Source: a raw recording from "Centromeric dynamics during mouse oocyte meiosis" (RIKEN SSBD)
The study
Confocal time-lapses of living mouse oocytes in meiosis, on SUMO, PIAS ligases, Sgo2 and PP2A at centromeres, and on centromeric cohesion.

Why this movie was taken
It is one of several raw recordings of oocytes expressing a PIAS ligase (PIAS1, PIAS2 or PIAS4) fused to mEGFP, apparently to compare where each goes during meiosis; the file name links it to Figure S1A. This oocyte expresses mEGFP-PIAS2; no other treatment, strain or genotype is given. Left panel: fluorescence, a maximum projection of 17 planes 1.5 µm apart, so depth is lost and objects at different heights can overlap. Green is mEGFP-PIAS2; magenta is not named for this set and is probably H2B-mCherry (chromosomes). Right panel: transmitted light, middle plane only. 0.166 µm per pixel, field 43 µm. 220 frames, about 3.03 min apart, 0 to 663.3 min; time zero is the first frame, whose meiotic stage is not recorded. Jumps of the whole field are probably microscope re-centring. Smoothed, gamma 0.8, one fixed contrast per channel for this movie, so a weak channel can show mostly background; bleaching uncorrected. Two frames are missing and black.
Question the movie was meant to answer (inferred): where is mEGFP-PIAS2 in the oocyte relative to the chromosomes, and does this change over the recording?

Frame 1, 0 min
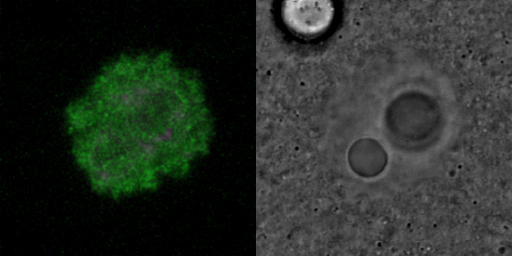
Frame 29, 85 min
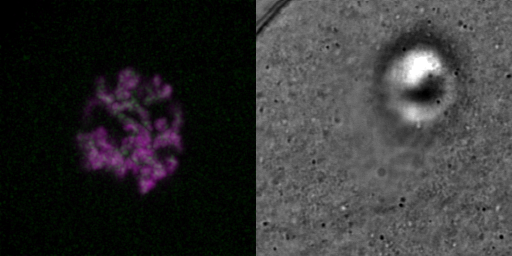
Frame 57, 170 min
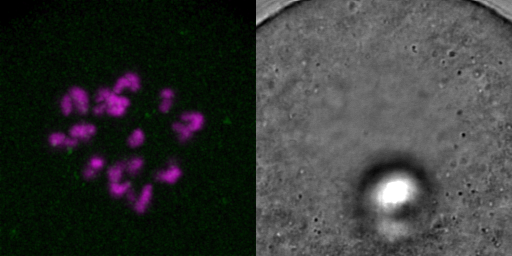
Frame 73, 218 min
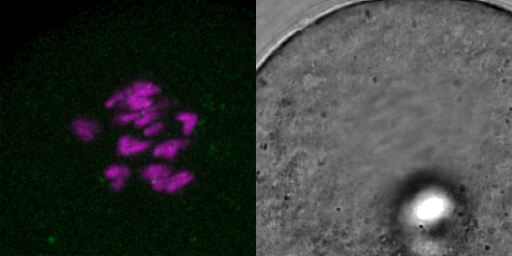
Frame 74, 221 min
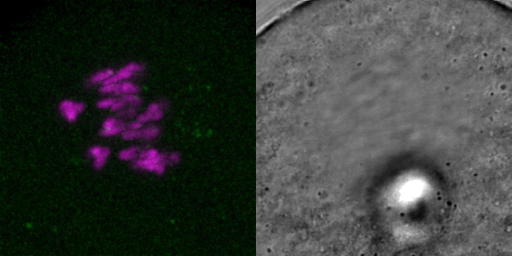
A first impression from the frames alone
A transient thread-like PIAS2 pool survives loss of the nuclear pool and does not simply copy the chromatin signal. Seen: as nuclear PIAS2 disperses at about 67-82 min, thin threads remain among the chromosomes. At 76 min several threads are PIAS2-rich with little of the probable H2B signal, especially at the periphery. They are gone by about 97 min while chromosomes stay bright and cytoplasmic PIAS2 later rises, so bleaching alone is a poor explanation. Inference: this could be PIAS2 on chromosome axes (cohesin or condensed axial proteins) during condensation, or on envelope or lamina remnants at the nuclear edge. It suggests two separate chromosome-bound phases, this one and the later spots.

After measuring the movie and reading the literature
PIAS2 briefly lingers on condensing egg chromosomes
In two of three mouse egg cells filmed as the nucleus broke down, tagged PIAS2 lingered on the condensing chromosomes for minutes after it had left the spaces between them, while in the third, dimmer cell no such lag was measured.

The decisive tests, single planes, an mEGFP-NLS control and axis or lamin markers, cannot be run on these files, and one of three PIAS2 oocytes did not show the lag.

When a mouse oocyte resumes meiosis its large nucleus dissolves and the chromosomes condense. In this oocyte thin mEGFP-PIAS2 threads linger as the nuclear outline fades at about 73-76 min. From 76 to 88 min, green in the gaps falls to 0.15 of its value, while summed nuclear green falls to 0.33; it is nearly gone by 94 min while the histone signal keeps rising. Bleaching cannot do this. Compaction flatters the picture, however: total nuclear green is already down to 46% at 76 min.

The lag appears in 2 of 3 PIAS2 oocytes. L2 repeats it for a shorter time. In L1, dim over a high background, gaps and chromatin fade together. PIAS1 shows it in 1 of 2 and PIAS4 in 0 of 1, so no ligase difference can be claimed.

PIAS2 does not simply mirror the histone label in the 2 oocytes tested. Fine-scale correlation is 0.41-0.58 in this one, where a noisy copy would give 0.73-0.87; L2 gives 0.20-0.41 against 0.59-0.67 at frames 10-13. Misregistration is excluded. The PIAS4 control matched its copy model in two frames but fell short by 0.07-0.13 in two earlier ones, so modest shortfalls mean little; those of PIAS2 are larger (0.22-0.42).

There are no threads lacking chromatin. Strong green lies on H2B-positive threads, whereas later cortical filaments register as about 90% off-chromatin. Peripheral chromosomes looked green because they are dim in H2B beside the crowded centre. This argues against lamina remnants. An axial core is not supported: threads are 1.03 um wide against 0.69 um for late spots, and the slight narrowing (0.94) could be optical. A preference for less compact chromatin is only a suggestion; the skew vanishes by 91 min.

Maximum projection overlaps objects and lowers any co-localisation score, and smoothing widens threads. Neither would make green vanish from gaps before chromatin, but projection could contribute to the weak H2B match.

The likeliest account (about 65%, mechanism untested) is a chromatin-associated pool unmasked as soluble protein escapes, then released. Release of chromatin proteins at M-phase entry is established knowledge. The nearest opened paper follows worm SUMO at breakdown; only this mammalian PIAS2 case is left as new, and the source's Figure S1A, not accessible, may already show it.

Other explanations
1) Chromosome axis (cohesin, SYCP3, condensin): about 0.1. For: not H2B-proportional; width ratio PIAS2/H2B 0.94 (95% interval 0.90-0.98) in L3. Against: L2 0.92 (0.82-1.05) includes 1; green/red optics alone narrow green; threads are 1.03 um wide while late PIAS2 spots in L3 measure 0.69 um. No axis marker.
2) Envelope or lamina remnants: below 0.05. Strong green sits on H2B threads; edge enrichment is small and then reverses. No lamin marker.
3) Copy of H2B or bleed-through: below 0.05. Correlation is below the copy model and green vanishes while red rises. Caveat: PIAS4 itself fell short of the model in 2 of 4 frames, by less.
4) Bleaching or focus loss: below 0.03.
5) Generic behaviour of an overexpressed nuclear fusion, trapped or slowly diffusing among condensing chromosomes: about 0.2. L1 and PIAS1 L13 show that the lag is variable. PIAS4 lacks it, but in one oocyte.

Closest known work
Nearest opened: PMC4268692 (passages), C. elegans embryos: mCherry-SUMO is released to the cytoplasm at nuclear breakdown and rises on chromatin by metaphase; PIAS GEI-17 at the metaphase plate. Same: SUMO-pathway relocation at breakdown. Differs: mitosis, worm, SUMO rather than PIAS followed live, gain rather than transient retention and loss. Left as new: the lag and non-H2B pattern of a mammalian PIAS in 2 of 3 oocytes.
PMC9194678 (passages): mouse oocytes; SUMO in nucleolus and pericentromeric heterochromatin, PML around chromosomes after breakdown. Fixed cells, no PIAS2.
PMC8206635 (passages): review; SUMO2/3 at centromeres, PIASy in embryos. No PIAS2 in the passages.
PMC4616058 (passages): SENP3 and SUMO-2/3 in mouse oocytes. No PIAS2 in the passages.
PMC5222697 (abstract only): worm oocyte PIAS and the ring complex. PMC1762334 (abstract only): PIAS-gamma in human cells.

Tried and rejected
H2B-free threads: rejected by ridge and area tests with a working positive control. Rim enrichment: small, then reversed. Misregistration: rejected. Bleaching: rejected. Thin axial core: not supported, not excluded. PIAS2/PIAS1 versus PIAS4 as a firm ligase difference: dropped, because L1 and PIAS1 L13 show no lag. Not run: copy model on L1 and L13, transmitted-light timing in the other movies. Cannot be run here: single planes, mEGFP-NLS, axis and lamin markers. One literature search was refused, allowance used up.

